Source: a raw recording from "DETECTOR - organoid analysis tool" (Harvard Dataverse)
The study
The authors work on prime editing of CFTR mutations that cause cystic fibrosis. DETECTOR uses machine-learning models to analyse organoid responses in the forskolin-induced swelling assay. Forskolin raises cAMP, which opens CFTR channels if they are functional; fluid then enters the lumen, so organoid size is the readout.

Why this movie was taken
It is one of many recordings, deposited as a fragment of the training set. It shows living organoids from donor line 242-CF (intestinal or rectal origin is inferred), position s5 of an experiment labelled PE, probably prime editing. CFTR genotype and whether this well was edited, drug-treated or a control are not recorded. Single-panel, low-magnification greyscale brightfield, no fluorescent marker, 512 x 512 pixels, pixel size unknown. Four frames cover time indices t1 to t4; frame 3 is black, meaning missing data. Real times are not recorded; the authors' 10 min steps suggest about 10 to 40 min after forskolin (dose unknown). No pre-forskolin frame is included, and the series apparently continued to t6. Contrast is fixed; there is no registration or illumination correction, so the field may shift and brightness is uneven.

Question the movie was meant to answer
Do the organoids change in size or appearance after forskolin, and do they all behave alike?

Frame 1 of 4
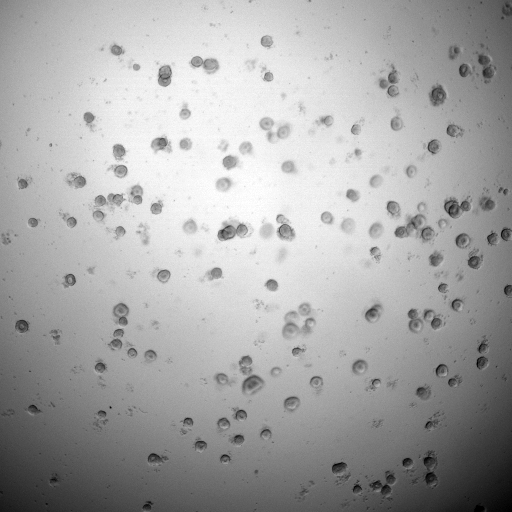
Each round body is an organoid from donor 242-CF, a closed shell of epithelium (probably intestinal or rectal) growing in a three-dimensional gel, which is why organoids at other depths look blurred. In such organoids the apical membrane faces the sealed lumen. Forskolin activates adenylyl cyclase, cAMP rises, and PKA phosphorylates CFTR so that the channel can open. Chloride and bicarbonate leave through it, basolateral NKCC1 reloads the cells with chloride, sodium follows between the cells, and water follows by osmosis. The shell then stretches, so swelling reports how much working CFTR reaches the apical surface.

Here, probably about 10 minutes into forskolin, most organoids are small, compact and dense, and only about a third show a paler centre that is probably a lumen. One organoid at the left, below mid-height, already has an open oval lumen filling very roughly a fifth of its cross-section. The largest, an angular oval body low in the centre, instead holds a dense core inside a paler band, so its size need not mean more fluid. In untreated CF intestinal organoids the lumen is small, under 10% of organoid area in one study, consistent with limited CFTR function (PMC10572896). The compact look here fits that, but young or small organoids could look the same. Granular clumps beside some organoids are probably shed or dying cells. Without a pre-forskolin frame, early swelling cannot be excluded, and this frame serves as the reference for later change.

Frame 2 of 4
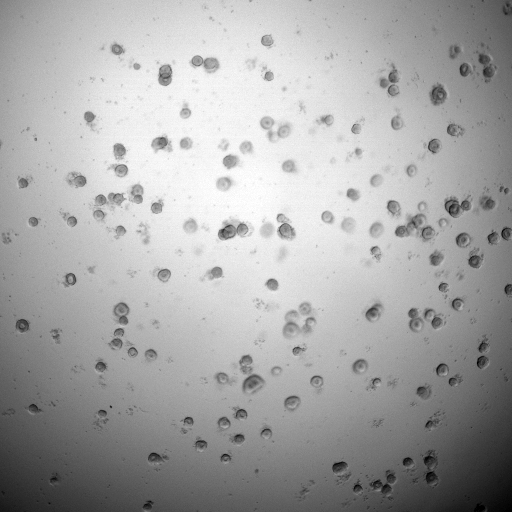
Most organoids have gained no measurable luminal fluid over this interval, probably about 10 minutes, but a few have begun to fill. Followed one by one, the typical organoid's cross-section is unchanged, half of them staying within about 2%, and the large oval organoid low in the centre has not widened. The whole population shifts together very slightly, so that movement is not a response.

In other work, forskolin swelling of intestinal organoids is read within an hour (PMC10572896), and CF organoids with little functional CFTR respond far less than wild-type ones (PMC8356249). The flat majority therefore fits too little apical CFTR conductance: cAMP may be high, but without a chloride exit, sodium and water have no drive to follow. It remains early, however, and slow secretion could still be below what this magnification resolves.

The organoid at the left, below mid-height, behaves differently. Its oval lumen, already open, widens by roughly 40% in cross-section while its outer outline grows less. A small organoid a little below and to its right also gains a paler centre, and two others at the far left and upper left change faintly the same way. These few are probably secreting into their lumens. A general focus change is unlikely, because the edges of the rest keep the same sharpness.

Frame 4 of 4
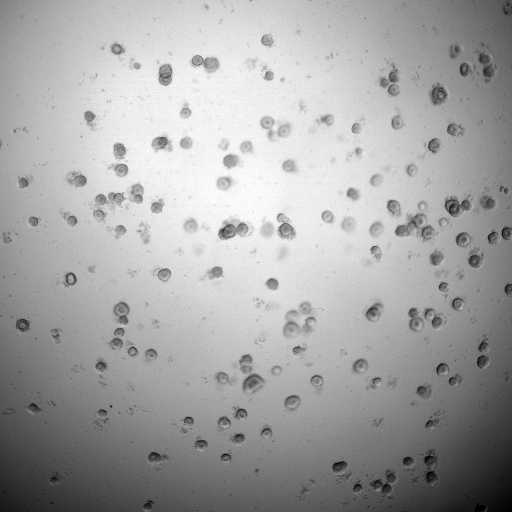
The few organoids that had begun to fill continue to open their lumens, while the rest still do not swell after a longer gap, probably about 20 minutes because one time point is missing. The typical organoid has the same cross-section as in the first frame, half of them within about 3%, and touching neighbours have not pressed further into each other. By probably about 40 minutes, slow onset is a weaker explanation, so low CFTR-driven secretion remains the likeliest reading for this majority. Filling before the first frame cannot be excluded.

The organoids do not behave alike. The left-hand one now has a wide, clear lumen, roughly twice its first-frame cross-section, inside a thinner wall, while its outer cross-section has grown only about 7 to 20%. That is how a thick-walled shell should fill: the lumen expands first and the outer diameter lags. At least three others have gone the same way more weakly: the small one nearby, one at the far left edge and one near the upper left, each now with a clearer pale centre than before. The change runs in the same direction across both intervals, while most other organoids keep the same edge sharpness, so a field-wide focus drift is unlikely, though a small tilt of a single organoid cannot be excluded. These few probably secrete fluid, which also argues that forskolin reached the well. The movie cannot say whether their CFTR is edited, drug-rescued or simply more active.

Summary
Each organoid is a closed epithelial shell from donor 242-CF, probably with its apical membrane facing the lumen. In such organoids, forskolin raises cAMP and PKA phosphorylates CFTR. Functional channels then release chloride and bicarbonate, while sodium and water follow and stretch the shell. Swelling therefore reports the whole chain, limited in many CF organoids by how much working CFTR reaches the apical surface.

At probably about 10 minutes (frame 1), most organoids were small and dense, and a minority had a pale centre; one at the left already had an open oval lumen. By about 20 minutes (frame 2), the typical organoid was unchanged in size, but the left-hand lumen had widened by roughly 40% and a small organoid nearby had begun to clear. By about 40 minutes (frame 4), the population still had not swollen. The left-hand lumen had roughly doubled in cross-section, and at least three others (the small neighbour, one at the far left edge, one near the upper left) had clearer lumens. Little net fluid entered most organoids, probably because CFTR conductance was low, while a few probably secreted.

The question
The movie answers this partly. Comparing frames 1, 2 and 4, the typical organoid does not change size, most staying within a few percent, so there is no collective swelling. They do not all behave alike: at least four of nearly 90 followed open their lumens progressively over both intervals. Field-wide focus drift is unlikely, because most other organoids, including most of their neighbours, keep the same edge sharpness. Another well of the same line and date, filmed from about the time of forskolin addition, shows the same mixed pattern more strongly: one organoid grows about 40% in cross-section and a few others open their lumens among about a hundred that barely change. That well's treatment is also unrecorded, so it is not a control. Swelling before frame 1, increases of a few percent, and responses after frame 4 cannot be judged. Without genotype, treatment or control wells, the movie cannot show whether CFTR is defective or whether editing worked.

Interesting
First, a few organoids fill while most do not. They may hold functional CFTR that the others lack, for example after rare editing events if this well was edited; in earlier prime editing of CF organoids, a single transfected organoid swelled with forskolin and unrepaired clones did not (PMC8356249). Uneven residual CFTR activity, or walls that thin and rearrange, would also fit. Confidence is moderate that the lumens open, low on the cause. Confocal z-stacks with a membrane dye, a CFTR inhibitor, and sequencing of single picked organoids would separate these.

Second, granular clumps sit beside many organoids from frame 1 onward. They could be dying cells, cells shed outward, or fragments left from passaging or editing; leaky or stressed shells would also swell poorly. The left-hand organoid opens its lumen with such a clump beside it, so the material does not by itself prevent filling. Confidence is moderate that the material is cellular, low on its origin. Viability dyes and a dextran leak test would help.

Third, the large oval organoid low in the centre holds a dense core within a paler band and stays stable. This could be mucus or shed cells in an old lumen, a folded wall, or two fused organoids. Confidence is low. Mucin and nuclear staining, plus imaging from before forskolin, would test this.

